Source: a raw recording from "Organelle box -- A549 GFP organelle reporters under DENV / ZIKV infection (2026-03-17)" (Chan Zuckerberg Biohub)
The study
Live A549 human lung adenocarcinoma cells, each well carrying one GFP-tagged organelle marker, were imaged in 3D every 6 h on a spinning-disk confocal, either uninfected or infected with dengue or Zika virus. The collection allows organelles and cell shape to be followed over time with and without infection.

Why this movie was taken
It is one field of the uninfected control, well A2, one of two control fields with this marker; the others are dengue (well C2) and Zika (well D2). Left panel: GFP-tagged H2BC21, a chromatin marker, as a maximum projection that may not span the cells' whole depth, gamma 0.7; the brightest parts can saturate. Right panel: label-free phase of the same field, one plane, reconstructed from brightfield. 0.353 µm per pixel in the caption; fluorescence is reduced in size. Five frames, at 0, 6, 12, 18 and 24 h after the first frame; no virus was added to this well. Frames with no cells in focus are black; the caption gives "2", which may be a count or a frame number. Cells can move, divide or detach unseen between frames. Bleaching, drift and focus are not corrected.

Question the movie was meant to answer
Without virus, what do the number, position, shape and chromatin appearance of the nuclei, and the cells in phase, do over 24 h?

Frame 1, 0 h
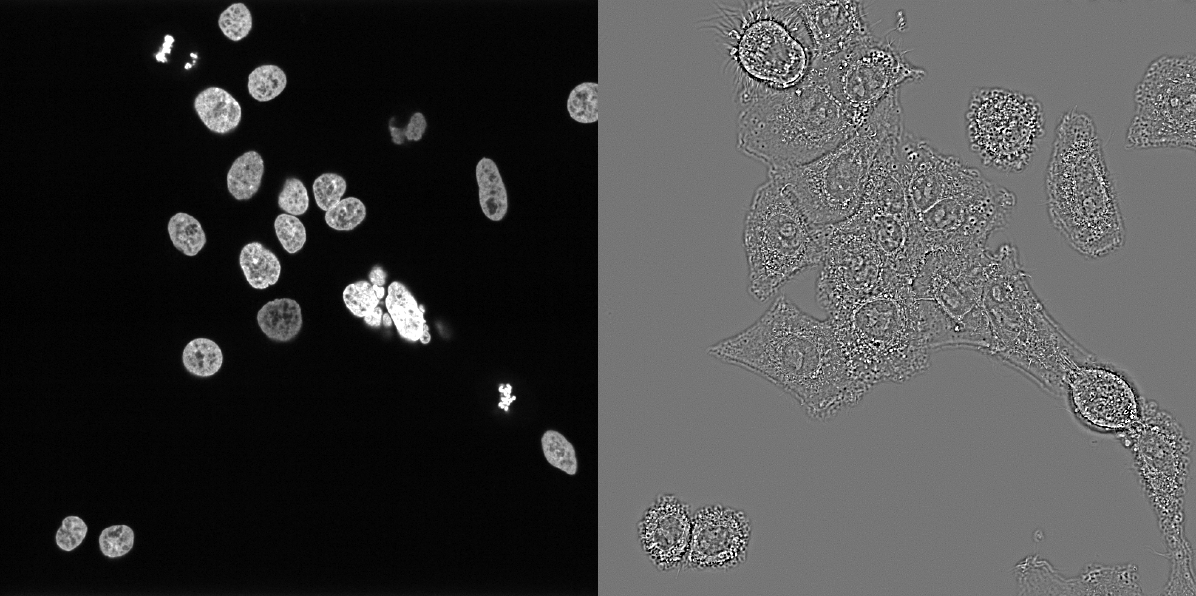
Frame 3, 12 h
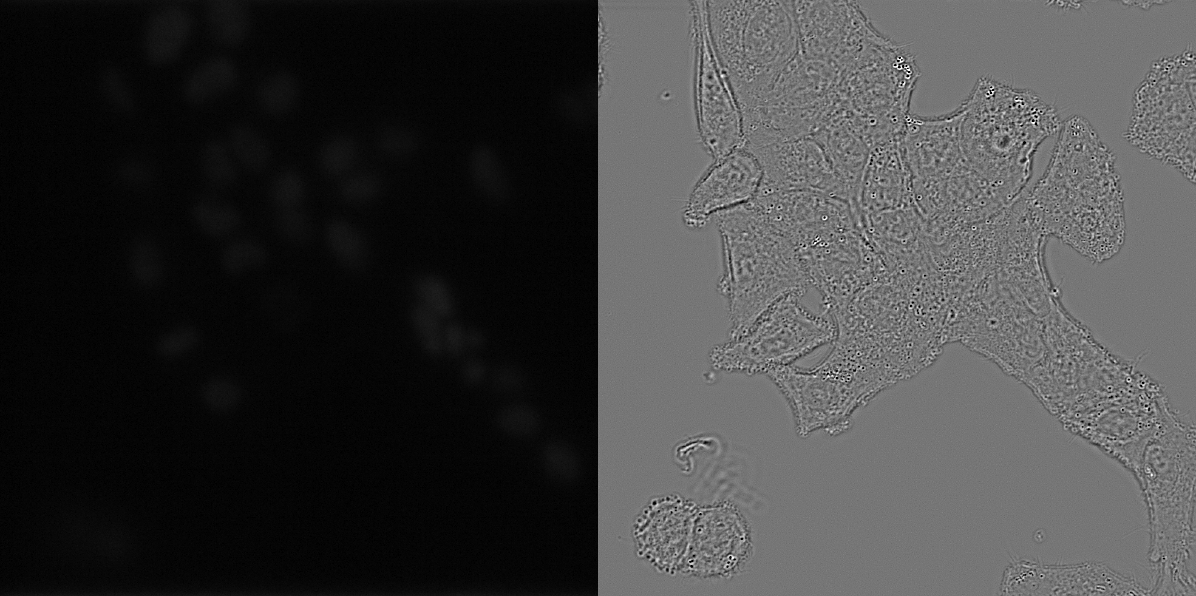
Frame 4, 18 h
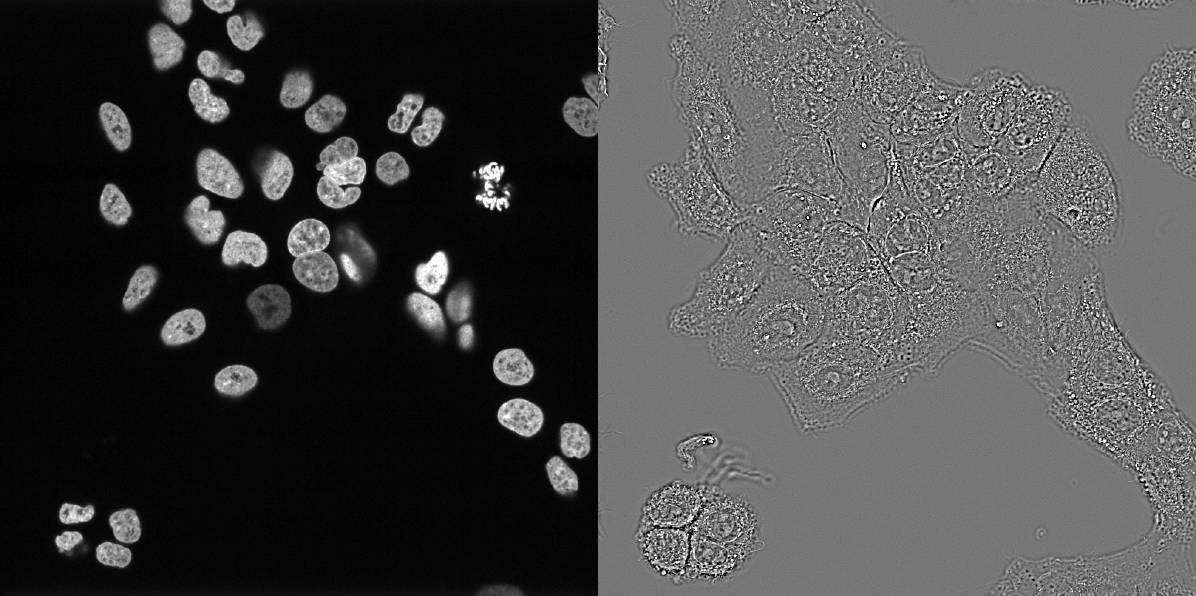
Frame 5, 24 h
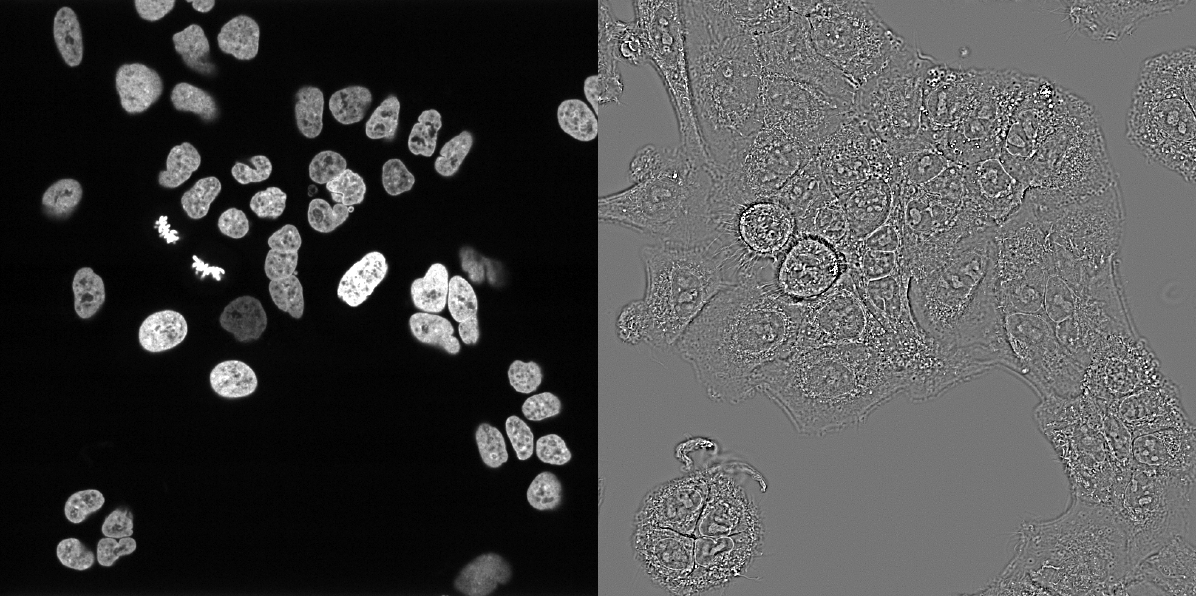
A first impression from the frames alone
A flat cell shows disordered, unequal chromosome groups, then its chromosomes vanish without an obvious daughter pair. An isolated elongated cell at 0 h has joined the island by 12 h with its nucleus in nearly the same place. At 18 h a nucleus at that place has become condensed chromosomes in two ragged, unequal groups with stragglers, while phase shows little rounding. By 24 h that place is flat cytoplasm without a clear nucleus, and only a blurred two-lobed nucleus or pair lies farther down the margin. Early prometaphase in a cell about to round is the ordinary reading. Poor rounding with a defective or multipolar spindle, then slippage into a lobed tetraploid cell, is a more interesting inference. The intact sheet gives no sign of death.

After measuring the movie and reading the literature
Flat cell caught early in mitosis, fate unseen
One cell at the edge of an uninfected island was filmed in an early stage of division before it had rounded up, and six hours later its chromosomes were gone from that spot, as a normal division would allow, although its daughters could not be identified.

The tests that would settle this, minute-scale imaging, a spindle marker and the z-stacks, could not be run, so the cell's fate is unknown and everything below rests on one cell seen mitotic in one frame.

The cell is real. It is isolated and flat at 0 h, lies against the island by 12 h with one nucleus in about the same place, and at 18 h holds condensed chromosomes while phase shows a broad, granular, unrounded cell. Among 22 mitotic figures picked by eye in six movies, its chromosomes are the second most spread and its phase rim the faintest of the in-focus frames.

The groups are not clearly unequal. At low and middle thresholds the chromosomes form one connected body with two small specks; cuts through its neck leave 41-53% of the signal above, or 37% for one higher cut, and about a fifth to a quarter of the pixels saturate. The projection could join material from different heights. The filled figure is as large as an interphase nucleus, which holds for 2 of 22 figures; the other 20 are smaller. This fits early prometaphase, before congression. I tested a stronger idea, that it keeps this nucleus's own outline, and it failed: 7 of 14 other nuclei overlap the figure better than its own. Broadly similar loose rings occur in 2 of 5 other movies, both from infected wells, and not in the other control field; neither is as flat. A rosette is a described step of normal alignment. Rounding normally starts in prophase, so this cell is late or hides height outside the one phase plane; that counts against the plain reading.

At 24 h the old footprint has no chromatin above background, which a division lasting under six hours would allow. The upper cluster goes from five nuclei to six, and a blurred two-lobed body appears lower down. Neither can be assigned: nuclear matching was unreliable, and one of its best links would make a candidate daughter an older neighbour. Slippage therefore has no positive evidence and is not excluded. The intact margin gives no sign of death.

Flat mitosis leading to capture defects and polyploidy is known from confined or adhesion-locked cells. The nearest opened paper is PMC5832872; what is left as new is one unperturbed example with unknown outcome. I commit to early prometaphase (about 75%) followed by unseen ordinary division (55-60%), of low interest.

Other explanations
1. Flat mitosis with a defective or multipolar spindle, still ending in division: about 15%. For: least rounded of the in-focus figures, small outlying chromosomes; flat mitosis is linked to spindle defects. Against: near-equal halves, nuclear-sized figure, no evidence of a third pole; no spindle marker.
2. Slippage into one lobed nucleus, the body at (479,267): about 5%. For: it is new at 24 h and two-lobed. Against: integrated signal 233, below most nearby nuclei (a lower bound, as it is blurred); it may be two nuclei or a neighbour out of focus; the upper cluster also gains one nucleus.
3. Early anaphase: about 5%. For: two masses of near-equal signal. Against: joined by chromosomes, with arms in several directions, unlike the paired plates in DENV_7 frame 3 and DENV_5 frame 4.
4. Artefact: projection could merge separate levels into one body or draw a void, and saturation and gamma alter apparent size and group balance; they do not create condensed chromosomes or their loss. Phase is one plane and may miss height. Drift by static debris is (-4, 2) px.
5. Death or detachment: margin and sheet intact at 24 h; not otherwise tested.

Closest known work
Nearest opened: PMC5832872 (passages), which describes the prometaphase rosette as a step between NEBD and congression. Same: loose early chromosome arrangement. Differs: kinetochore study; cell flatness not examined in the passages read.
PMC7423972 (opened, passages): review; rounding starts in early prophase, and flattening by confinement impairs chromosome capture and prolongs arrest. Differs: imposed flattening.
PMC5778756 (opened, passages): HeLa cells kept flat by active Rap1 go through NEBD and spindle assembly; multipolar divisions with Taxol. Differs: forced flatness.
PMC9106588 (opened, passages): kindlin mutants stay flat in M phase, with spindle defects and polyploidy. Differs: engineered fibroblasts.
PMC2719800, PMC13325660 (abstracts only): multipolar spindles or mitoses in cancer cells.
Left as new: only one unperturbed A549 example, with its outcome unknown.

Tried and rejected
Own-nucleus overlap: failed its control, so an earlier claim that the figure keeps the old nucleus's outline was dropped.
Nuclear matching from 18 to 24 h (6 x 7 pairs): the two position-clear links did rank first (0.90 each), but another nucleus (e) matched an implausible one best (0.91), and margins were small. It also ranked one of the 18 h indented pair best with the nucleus at (453,153) (0.89), which, if true, speaks against that nucleus being a daughter. Not used.
Whole-frame phase registration gave (-22, 51) px against (-4, 2) for static debris; not used.
At 12 h the nucleus is too dim and defocused to size.
Rim darkness fails on defocused frames (other control frame 2: 0.003 in a visibly round cell). Figures were picked by eye, so the 22 are not a full census.

